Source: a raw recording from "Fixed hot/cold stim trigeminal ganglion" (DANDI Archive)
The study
The authors use two-photon calcium imaging in larval zebrafish while flowing water is warmed and cooled in a fixed sequence. They target the trigeminal ganglion, which holds the head's somatosensory neurons; the archive also names the lateral hypothalamus.

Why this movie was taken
It is one of several planes (index 5) from fish 53, 6 days post fertilisation, nac -/-; Elavl3-H2B:GCaMP6s, each plane with its own run; it was not chosen for its content. Single grey panel: nuclear GCaMP6s in neurons, brighter as calcium rises. The field can include neighbouring brain and ganglia; no structures are labelled. The file name says 'vglut', possibly a second label. 0-1073 s, 198 frames, each averaging 5.4 s, so brief events are blurred; 0.434 µm per pixel, field about 167 µm wide; fixed contrast, light smoothing. No correction for motion or bleaching; sideways or depth shifts can mimic activity. Water temperature, roughly linear between points: 25 °C at 0 s, 19 at 78, 25.4 at 105, 31 at 173, 29 at 195, 34 at 225, 32 at 254-319, 19 at 413, 18-19 until 509, 25 at 542-626, 32.5 at 663, 32 at 734, 26 at 805, 25 at 865, 19 at 920, 18 at 971, 29 at 1007-1020, 26 at 1052, 32 at 1073.

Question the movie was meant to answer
Does fluorescence of neurons in this plane change with water warming or cooling, and if so where and when?

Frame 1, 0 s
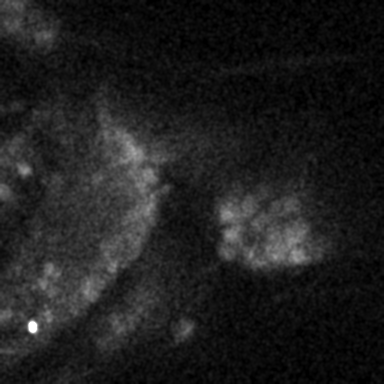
The compact cluster of neurons lying outside the brain is probably the trigeminal ganglion, the relay through which a larval zebrafish feels touch, irritants and temperature on its head. Each trigeminal neuron sends one branch to free endings in the skin and another into the hindbrain. In other work on larval fish, some of these neurons respond to heating and others to cooling; heat-gated channels such as TRPV1 contribute to the warm responses. When the endings depolarise, spikes reach the soma, voltage-gated channels admit calcium, and the rise spreads into the nucleus, where H2B-GCaMP6s reports it slowly, over seconds.

The water will now cool to 19 °C, warm in steps to 34 °C, then cycle again, testing which neurons follow temperature and which follow its change.

At 25 °C the ganglion shows packed, rounded nuclei of moderate, uneven brightness, separated by a dark gap from the curved edge of the brain, where nuclei line the margin around dimmer tissue, perhaps neuropil. Smaller groups beside the brain may be other cranial ganglia. One compact spot within the brain far outshines its neighbours; it could be a very active or calcium-loaded cell, or something autofluorescent. A single frame cannot separate resting calcium from indicator expression, so this is only the baseline.

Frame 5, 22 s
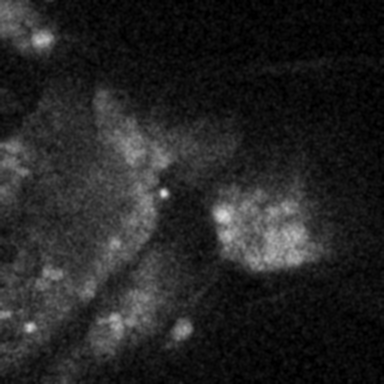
The preparation is probably settling in depth as the water cools from 25 to about 23 °C, so little here can yet be credited to cold. Anatomy changes along with brightness: the brain margin alters its outline, the cell group between brain and ganglion becomes fuller and sharper, and a new compact spot emerges at the brain edge while the intense spot inside the brain fades steadily. Calcium can brighten nuclei, but it cannot reshape tissue borders, so the plane is most likely sliding through neighbouring layers. The fading of that inner spot therefore need not mean a cell falling silent.

In the trigeminal ganglion, one nucleus at the edge facing the brain brightens progressively, more than most of its neighbours. A cold-sensitive neuron firing as the head skin cools would produce this slow nuclear rise, but so would that nucleus coming into focus. It remains only a candidate; if it is cold-driven, it should dim on rewarming and brighten again at the next cooling.

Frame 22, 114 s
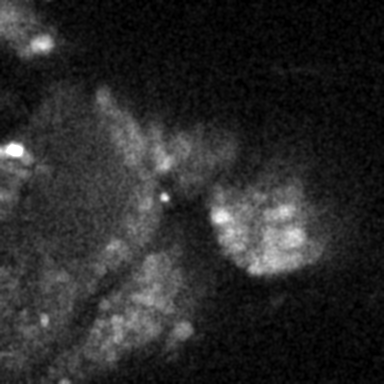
A cell in the separate small group beyond the brain's tapered end gives the best cold response here. Its nucleus brightens by roughly a fifth at 65-71 s, as the water falls from about 22 to 20 °C, while the plane stays where it was from 44 s. Cooling-driven firing would load nuclear calcium this way. It dims by 87 s as the plane slides, then is bright again at 114 s in a different plane near 26 °C, so depth also changes it.

The trigeminal ganglion gives no clear cold response. The candidate nucleus facing the brain stays bright to 65 s, dims around 82-98 s and recovers by 114 s, but the whole ganglion and the brain-edge spot follow the same course. By 114 s the ganglion's outline is rounder and the group beside the brain fuller, so its newly bright nuclei cannot be called warm-responsive. Two intense spots deep in the brain flare around 82 s while most tissue dims, probably because the plane has returned near its starting depth.

In the inner brain cluster, one neuron is dim at 87 s, bright by 93 s and brilliant at 98-114 s, as the water warms from 21 °C. At its onset the brain margin still resembles the earlier plane, so leaving the cold, or reaching mild temperatures, is probably exciting it.

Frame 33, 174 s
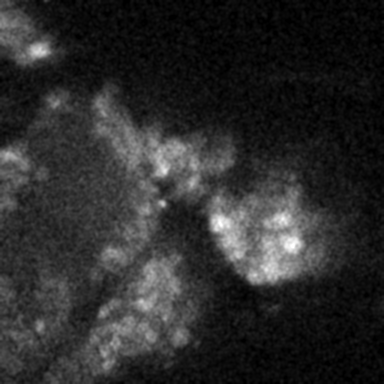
Two trigeminal neurons give the best warm-response candidates so far. As the water reaches about 31 °C, at 163 s, two nuclei along the ganglion's lower margin stand about one and a half times brighter than they do at other moments with the tissue at the same depth. Heat-gated channels in their skin endings could be driving spikes that load the nuclei with calcium. Both are ordinary again by 169 s although the water stays at 31 °C, so the drive is probably a brief burst on rapid warming or on crossing a threshold. The plane also begins to shift then, which may hasten the fade of one of them: the group between brain and ganglion sharpens, a cell appears at the brain's margin and the brain-edge spot fades. The different ganglion nucleus that is bright at 174 s was also bright at 114 s, so it is not a new response.

The nucleus facing the brain stays bright throughout, probably reflecting steady calcium or strong expression.

Activity in the inner brain cluster passes between neighbours. The first neuron, bright since the water left the cold, dips at 136 s, is brilliant again at 142-147 s, then drops by 158 s as the water warms from 26 to 30 °C. A second nucleus just beside it brightens meanwhile, to a peak at 153 s. The plane is moving too, but two cells tuned to milder and warmer water would do this.

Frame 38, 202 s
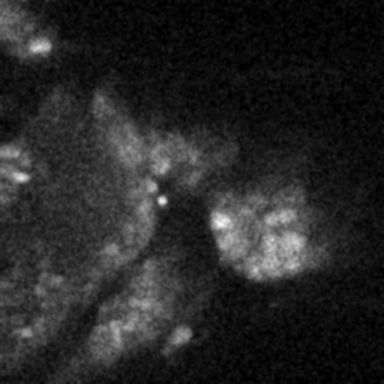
No clear temperature response can be separated from tissue movement as the water dips from 31 to 29 °C and begins to warm again. One cell in the small group between brain and ganglion brightens most, peaking at 185 s and fading by 202 s, but the whole group sharpens and fades with it, and its time course largely follows the plane's depth. A lagging warm response is possible, though not shown.

The trigeminal nucleus facing the brain peaks at 191-196 s, near the 29 °C dip, and is lower by 202 s. Slight cooling might excite it, but the evidence is weak because the plane shifts again: the intermediate group and the ganglion's upper part fade, the brain-edge spot returns, and a cell group beside the brain stands apart. The ganglion's other bright nucleus fades during this shift, so it need not have fallen silent.

The cell that brightens in the inner brain cluster at 202 s is the second, deeper-lying neighbour, not the neuron that fired when the water left the cold, which stays dim. It more than doubles between 191 and 202 s as warming resumes. Warm drive is plausible, but it returns with the shift, so defocus may account for its earlier dimness.

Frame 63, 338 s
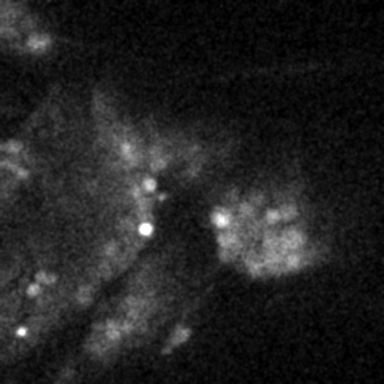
As the water climbs toward 34 °C, several neurons light up one after another, giving the clearest heat responses so far. One lower-margin trigeminal nucleus, of the two that flashed in the earlier warming, rises at 207-212 s, near 32-33 °C, and is almost back by 218 s. A cell at the brain margin is dim at 212 s and brilliant at 218 s. Then, between 218 and 223 s, the trigeminal nucleus facing the brain and one in the ganglion's upper middle leap far above their neighbours. A neighbour touching the upper-middle nucleus does not make that leap relative to the ganglion, so movement alone cannot explain it; heat-driven spikes admitting calcium, with thresholds or receptive fields that differ between cells, would.

The two trigeminal nuclei stay high until about 256 s, then decline as the water settles at 32 °C, which suggests adaptation, sensitivity to warming, or a threshold above 32 °C. The brain-facing one still stands out at 338 s.

The brain-margin cell is not steadily on: through the 32 °C hold it repeatedly flares and falls back by half within one or two frames while the margin nucleus above it stays steady, as intermittent firing would. In the inner brain cluster, the second neuron is brilliant at 207-229 s and again at 294-310 s, another warm candidate. As cooling begins, reaching about 29 °C, no clear cold response appears.

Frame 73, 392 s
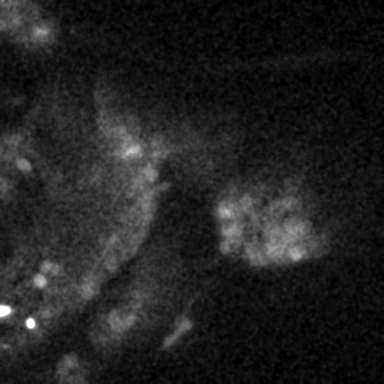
Cooling from about 29 to 22 °C recruits no clear cold-responsive neuron. Instead, signals that were high in the warmth decline. The trigeminal nucleus facing the brain dims gradually until it barely outshines its neighbours, and the upper-middle nucleus falls back with it. Both lose brightness relative to the rest of the ganglion, which loss of heat-driven spiking followed by slow clearance of nuclear calcium would do, but the plane is moving too. One nucleus at the lower margin ends slightly brighter, as it does whenever the tissue sits at this depth, so it is no cold candidate.

The brain-margin cell, brilliant at 338 s, drops by about a third between 349 and 354 s, near 27 °C, partly recovers by 365 s, then fades to the level of its surroundings by about 392 s. It flickered at least as deeply during steady warmth, so the first drop marks no particular temperature. Withdrawn warmth could explain the final loss, but the margin nucleus above it fades in parallel as the plane changes.

The tissue slides by several micrometres as it cools, roughly in step with temperature, and changes depth: the intermediate group fades, the margin smooths and a cell group below emerges. The intense body entering at the field's edge probably arrives by this movement, not by activation.

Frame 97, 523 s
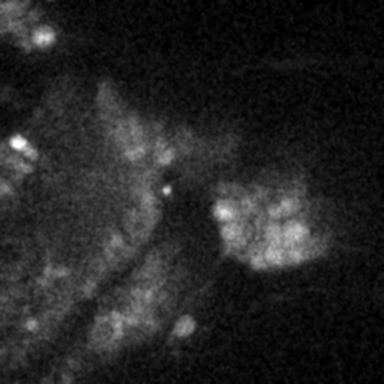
One cell in the separate group beyond the brain's tapered end is strongly bright through the cold hold, making it the best cold candidate so far. It is faint at 414 s, brighter by 425-447 s, and near its maximum at 479-501 s, with the water at 18-19 °C. The plane is drifting meanwhile, but once depth settles the cell is dimmer at 523 s, as rewarming reaches about 22 °C, than at 501 s. Firing sustained by cold would fit.

The brain-facing trigeminal nucleus also brightens from 436 to about 501 s, but mostly in step with the whole ganglion. The brain-edge spot returns in parallel, the inner cell cluster resharpens and the intense bodies deep in the brain fade, so the plane is probably drifting back toward an earlier depth and no trigeminal cold response is established.

The clearest rewarming event is in the inner brain cluster: one neuron is unremarkable at 501 s, rises by 512-517 s and is brilliant at 523 s, while its surroundings barely change. The neuron in the same place also brightened at the first rewarming, from about 21 °C. Two matching onsets support a response to leaving the cold, or to reaching mild water, over chance spontaneous firing.

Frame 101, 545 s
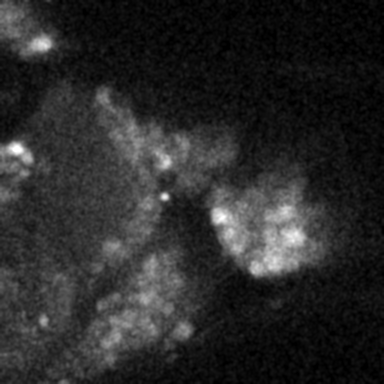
The inner brain neuron that lit up at 523 s brightens further to 528-534 s and then stays bright: it dims only partly at 539 s and at 545 s, with the water at 25 °C, is as bright as at 523 s. Sustained firing, or calcium that clears slowly from the nucleus, would do this; a brief burst tied only to the rate of warming fits less well now that warming has almost stopped. Its rise and peak come while the surrounding tissue changes only modestly, whereas its partial dimming coincides with a shift that brings its neighbours into view as separate nuclei.

That shift echoes the first rewarming: the ganglion's outline rounds, and the cell groups beside the brain fill out and sharpen. Temperature is therefore probably moving the tissue in a repeatable way, so recurrence with each warming cannot by itself prove a neuronal response. This neuron passes a stricter test, because it was dim before rewarming with the tissue at nearly the same depth.

In the trigeminal ganglion, the brain-facing nucleus simply stays bright. One nucleus at the lower margin and another deeper in the ganglion stand out more by 545 s, but only as the outline changes, so they are weak warm candidates.

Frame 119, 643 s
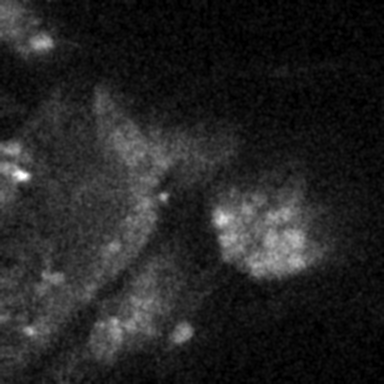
During the 25 °C hold, a neuron in the inner brain cluster stays brilliant without any temperature change to drive it, so it does not simply report warming rate. It is strong from about 566 to 621 s, then falls to about half within two frames, just as warming resumes. Firing maintained by mild water and silenced by warmth would fit, although spontaneous activity or drift could contribute.

A second nucleus just beside it is modestly raised from 588 s, then becomes brilliant at 637-643 s as the water warms to about 28 °C. Its neighbours change only modestly in that last step, so a warming-evoked calcium rise is plausible. The same handover from the first neuron to the second happened as the water warmed through 27-29 °C around 147-153 s, which suggests that the two adjacent cells prefer different temperatures.

The plane drifts slowly through the hold: the brain margin broadens, the cell group outside it shrinks, and a small cluster appears inside the brain. The trigeminal ganglion's lower-margin and deeper nuclei lose prominence gradually, which could be calcium clearance after rewarming or defocus. The brain-facing nucleus stays bright, and no clear trigeminal response to the new warming is visible yet.

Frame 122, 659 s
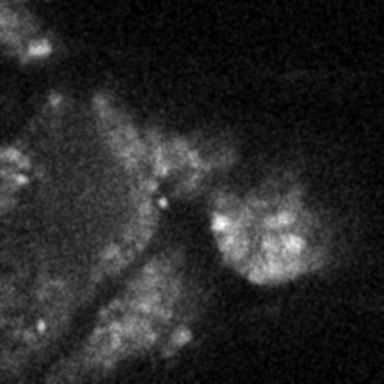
Two trigeminal neurons along the ganglion's lower margin brighten together at 648 s, as the water passes 30 °C, and lose most of that prominence by 654 s despite continued warming. A similar pair flashed near 31 °C at 163 s, and one of the two rose again at 207-212 s on the climb to 34 °C. The repeats make them good warm-sensitive candidates that fire briefly on crossing a threshold or while temperature rises quickly.

The tissue repeats its movement too: as at 174 s, the cell group between brain and ganglion sharpens just afterwards, while the group beside the brain fills out. But these nuclei do not stand out at other times when the tissue is at the same depth, so the flash is probably calcium. A fade within one or two frames is quick for nuclear GCaMP6s, so movement may still shorten it.

The second inner brain neuron, brilliant at 643 s, is dimmer by 648 s but still raised at 654 s, so it does not simply track rising temperature. The brain-facing trigeminal nucleus stays bright, and a deeper one stands out more by 659 s, but only as the plane shifts.

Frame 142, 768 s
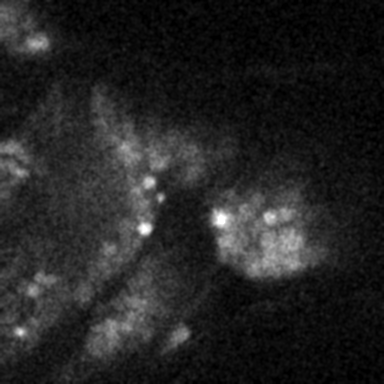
Several neurons are active intermittently during the 32 °C hold. The second inner brain neuron is brilliant from 708 to 746 s and dim by 757 s, when cooling has begun and while the tissue's depth barely changes. It was also bright in the first warm period, so warmth probably favours its firing.

A cell at the brain margin flares at 714 s, is back to baseline at 719 s, flickers again, and is brilliant at 752 s and at 763-768 s, as the water cools to about 30 °C. The nearby margin nucleus stays steady, so these are probably bursts rather than movement. The margin cell in the same place behaved alike in the first hold.

In the trigeminal ganglion, the brain-facing nucleus steps up at 686 s at constant temperature and stays high to 768 s, and the upper-middle nucleus flares at 719 and 763 s. These are the two that leapt near 34 °C in the first cycle. They are active in warm water again, but their timing within it is not set by temperature alone.

In the group between brain and ganglion, one nucleus peaks at 675-681 s, soon after the 32.5 °C maximum, and fades by 714 s. The whole group sharpens and dims with it, so drift explains much of this. No cold response is evident yet.

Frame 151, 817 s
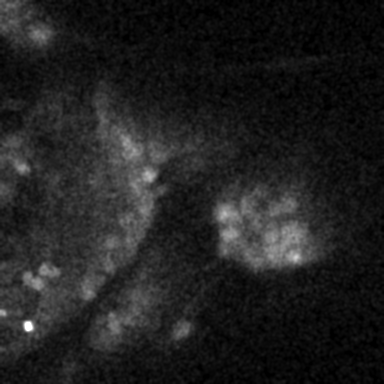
A brain-margin cell loses its signal early in this second cooling: it dims at 773 s and is gone by 784 s, near 28 °C, while the margin nucleus above it stays bright. It re-emerges weakly at 801-806 s, near 26 °C, and is lost again by 812 s. In the first cooling the cell in the same place also faltered near 27 °C, recovered and faded. Because it flickered just as strongly in steady warmth, the repeat supports less firing as warmth is withdrawn but no fixed switching temperature.

Trigeminal neurons repeat their earlier pattern as well. The brain-facing nucleus dims gradually and the upper-middle nucleus fades by 784 s, consistent with lost warm drive and slow calcium clearance. One nucleus at the lower margin, away from the brain, rises from about 784 s and is brightest at 817 s, but it looks much the same whenever the tissue lies at this depth, in warm or cold water, so it is not a cooling response.

The intermediate group fades and the tissue slides a few micrometres as inner brain nuclei sharpen, so focus still contributes; the intense spot deep in the brain shifts and brightens along with this movement.

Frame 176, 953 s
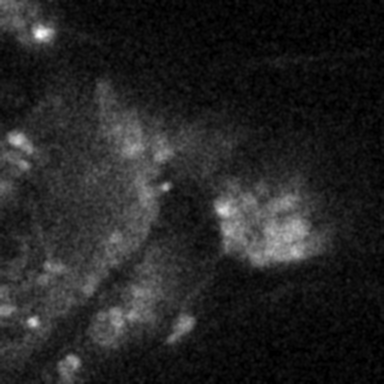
Cells outside the trigeminal ganglion brighten as the water cools from 25 °C to about 18-19 °C. The cell in the separate group beyond the brain's tapered end strengthens from about 893 s and is near its brightest at 948-953 s, as it was in the previous cold hold. When the plane returns at 926-937 s to where it lay at 817-850 s, the cell is about half again as bright in the cold as it was at 25 °C. That makes it the movie's best cold-responsive candidate. A pair of cells outside the brain, beside the opposite end of the imaged tissue, flares at 899-904 s, near 21 °C, and declines in steady cold; it may respond to falling temperature, though it comes into view with the same shift.

The trigeminal ganglion gives no clear cold response. The brain-facing nucleus strengthens at 861-882 s, weakens by 931 s and recovers by 953 s. The brain-edge spot follows it, while the inner brain nuclei and intense deep spot change oppositely, so the plane is probably moving between depths.

The brain-margin nucleus still visible at 861 s is gone by 882 s, near 23 °C, and stays absent at 931 s when much of the earlier plane returns; lost warm drive is plausible. In the inner cluster, one nucleus is moderately bright at 948-953 s, before rewarming begins; cold or spontaneous firing may contribute.

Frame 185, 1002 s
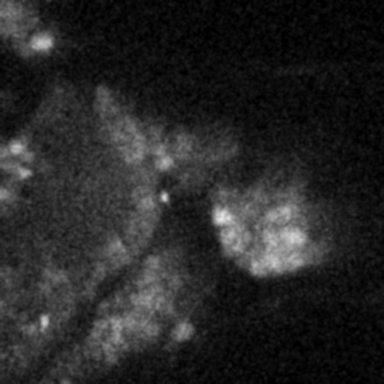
One inner brain neuron probably responds to the water leaving the cold. Its nucleus is only moderate at 970 s, stands out at 980 s near 20 °C, and is brilliant at 986-991 s as the water reaches about 24 °C, while the brain margin and ganglion keep their form. The neuron in the same place lit up at both earlier rewarmings, at 22 °C by 523 s and from about 21 °C in the first cycle. It then stayed bright at steady 25 °C, so input tuned to mild water after cold fits as well as input tuned to rapid warming; spontaneous firing is now less likely as the sole cause.

The cell in the separate group beyond the brain's tapered end does the reverse. It falls by about a third between 970 and 991 s, before the tissue shifts much, as expected of a neuron driven by cold.

By 1002 s the inner neuron has dimmed, but the tissue has also shifted, so this need not be calcium clearance. The trigeminal ganglion, little changed through 991 s, rounds and its brain-facing nucleus brightens with that shift. The neighbouring groups sharpen and fill out as in earlier rewarmings, so no trigeminal warm response is established.

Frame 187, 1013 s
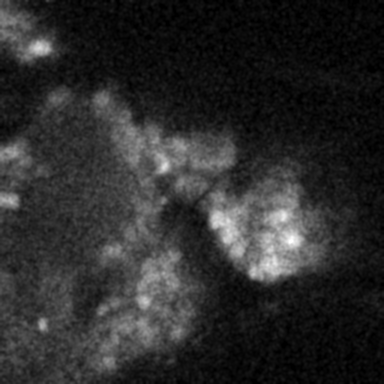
A cell just below the inner brain cluster begins to brighten as the water makes its fast rise to 29 °C, clearly by 1008 s and more at 1013 s. No earlier shift to this depth brought it up so strongly, so warming-evoked or spontaneous firing is plausible.

The trigeminal ganglion gives no such evidence. Two nuclei on its side away from the brain, one upper and one deeper, are bright at 1008-1013 s, but they brighten by similar amounts each time the plane moves to this depth, at 25 °C as well as above 30 °C. Focus therefore explains them, and a warm response is not supported. The brain-facing nucleus dims slightly despite the warmth.

The tissue is clearly moving through depth here. The group between brain and ganglion fills out into distinct clumps, the brain-edge spot almost vanishes, and the cell group beside the brain extends and resolves into separate nuclei. Along the ganglion's brain-facing edge, a row of nuclei sharpens below the bright one. The inner brain cluster blurs, so the rewarming neuron's decay cannot be followed here.

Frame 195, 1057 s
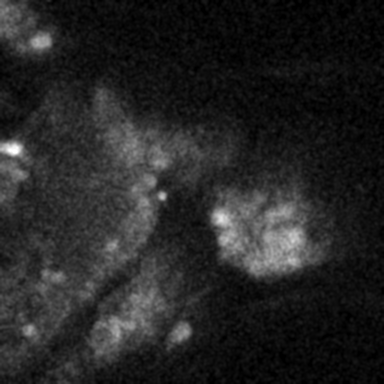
The tissue moves back toward its earlier depth as the water cools from 29 to about 26 °C, which supports temperature itself displacing the sample. Through 1035 s the group between brain and ganglion stays full, with individual nuclei sharpening. By 1051 s it fades, the brain-edge spot returns, the brain margin smooths and the ganglion contracts in outline, and the ganglion's upper and deeper nuclei lose prominence with it.

One trigeminal change precedes that shift. The brain-facing nucleus, subdued at 1013-1035 s, brightens by about a quarter at 1040 s, at 27 °C, and stays high to 1051 s. It also peaked in the 29 °C dip at 191-196 s, so slight cooling from warmth might excite it, but a small depth change or spontaneous firing could do the same.

The cell just below the inner brain cluster is brightest at 1019 s, on the 29 °C plateau, and back to baseline by 1029 s, before the main shift. Brief warm-related or spontaneous firing could explain it.

The inner-cluster nucleus that fired on leaving the cold is moderate through 1046 s, brilliant at 1051 s near 26 °C, and remains so at 1057 s. Renewed firing as the water cools into the mild range fits a preference for about 22-27 °C better than a response only to leaving cold, though the plane is shifting.

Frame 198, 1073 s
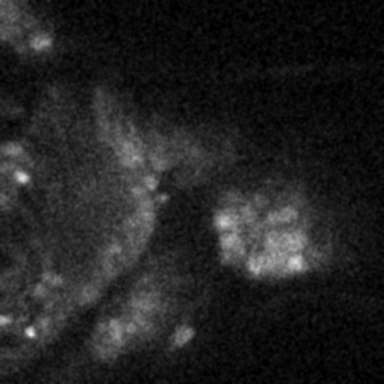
Two trigeminal neurons on the ganglion's lower margin brighten at 1073 s, as the final warming nears 32 °C. A similar pair flared near 30-31 °C at 163 and 648 s, and one of them rose at 207-212 s near 32-33 °C. They are therefore the ganglion's best warm candidates, plausibly driven by heat-sensitive endings in the skin. The ganglion lies at a different depth from the earlier flares, and at this depth the pair is not usually bright, which argues against focus alone. The recording stops before any decay can be seen. The brain-facing nucleus shows no added response.

In the inner brain cluster, the brilliant nucleus dims through 1062 s and no longer dominates by 1068 s. Its neighbour stands out at 1062 s, near 28 °C, and stays bright to 1073 s. Similar handovers accompanied warming through 27-29 °C at 147-153 s and at 626-643 s. The first cell may therefore prefer mild water and the second warmth, but the plane moves in the same direction at each handover, so drift could also exchange them. The deep brain spot brightens too, as it does whenever the plane reaches this depth.

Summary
Trigeminal neurons link free endings in the head skin to the hindbrain. When warming or cooling depolarises the endings, spikes admit calcium to the soma, and nuclear GCaMP6s reports it slowly. In this plane, the probable trigeminal ganglion showed brief, warm-related changes. A lower-margin pair brightened at 163, 648 and 1073 s, as warming reached 30-32 °C, and one of the two also rose at 207-212 s. The brain-facing nucleus and an upper-middle one leapt between 218 and 223 s, near the 34 °C peak, and were high again during the second warm hold.

Other cells changed more strongly. An inner-cluster neuron came on whenever the water left the cold (from 93, 523 and 980 s) and twice stayed bright at about 25 °C. Its neighbour was bright in warmth instead. A brain-margin cell fired intermittently near 34 °C (218 s) and through both warm holds. A cell in the separate group beyond the brain's tapered end was brightest in the cold, for its depth. Meanwhile the tissue slid by about 8 µm, closely in step with temperature, and changed depth during each warming. Many brightness changes, such as the intense deep spot and the ganglion's upper and deeper nuclei at 1008 s, follow depth and cannot be read as calcium.

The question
The movie answers it partly: some neurons change with temperature beyond what movement explains. In the trigeminal ganglion the best warm responders are the lower-margin pair, which stands out at 163, 648 and 1073 s against moments at matched depth, and the two nuclei that leapt at 223 s within one frame. No trigeminal cold response appeared in this plane. Among the other cells, the inner-cluster neuron responds to rewarming from cold (93-114, 523-534, 980-991 s), its neighbour is active in warmth (207-229, 294-310, 637-643, 708-746, 1062-1073 s), and the margin cell flickers in sustained warmth.

The cell in the separate group is cold-related: it rose at 65-71, 458-501 and 904-970 s, fell on rewarming, and was brighter in the cold than at matched depth above 23 °C. Recordings of two other planes from this fish show a cell in that group brightening in every cold period, below about 22 °C, which supports this. The same temperature-locked sliding occurs in those planes but is much weaker in one plane of another fish, so it probably belongs to this preparation. Firm answers need motion-corrected traces from each nucleus, a calcium-independent reference and more cycles with fixed focus.

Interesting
1. Two adjacent inner-cluster neurons hand over activity as the water warms through about 27-29 °C, at 147-153, 626-643 and 1057-1068 s. The first is bright in mild water reached from the cold, and again at 1051 s as the water cools to 26 °C; yet it stays dim at 25 °C in the second cooling. Context, not temperature alone, may set its firing. Confidence is moderate, since the plane moves the same way at each handover. Volumetric imaging with a calcium-independent nuclear marker would test this.

2. The brain-margin cell is intermittent, not slow: it repeatedly flares and falls by half within a frame or two while the nucleus above it is steady. It is seen only when the plane reaches its depth, mostly in warmth. Confidence is high that it fires, low that temperature controls it. Repeated long holds at several temperatures, with constant-temperature controls, would test it.

3. Trigeminal neurons are recruited in order on the climb to 34 °C: a lower-margin cell at 207-212 s, then the brain-facing and upper-middle cells at 223 s. They could differ in threshold or in where their endings lie. Confidence is low to moderate, since order was seen once. Slow and fast ramps would separate threshold from rate, local heating would map the receptive fields, and TRPV1 loss would test that channel.

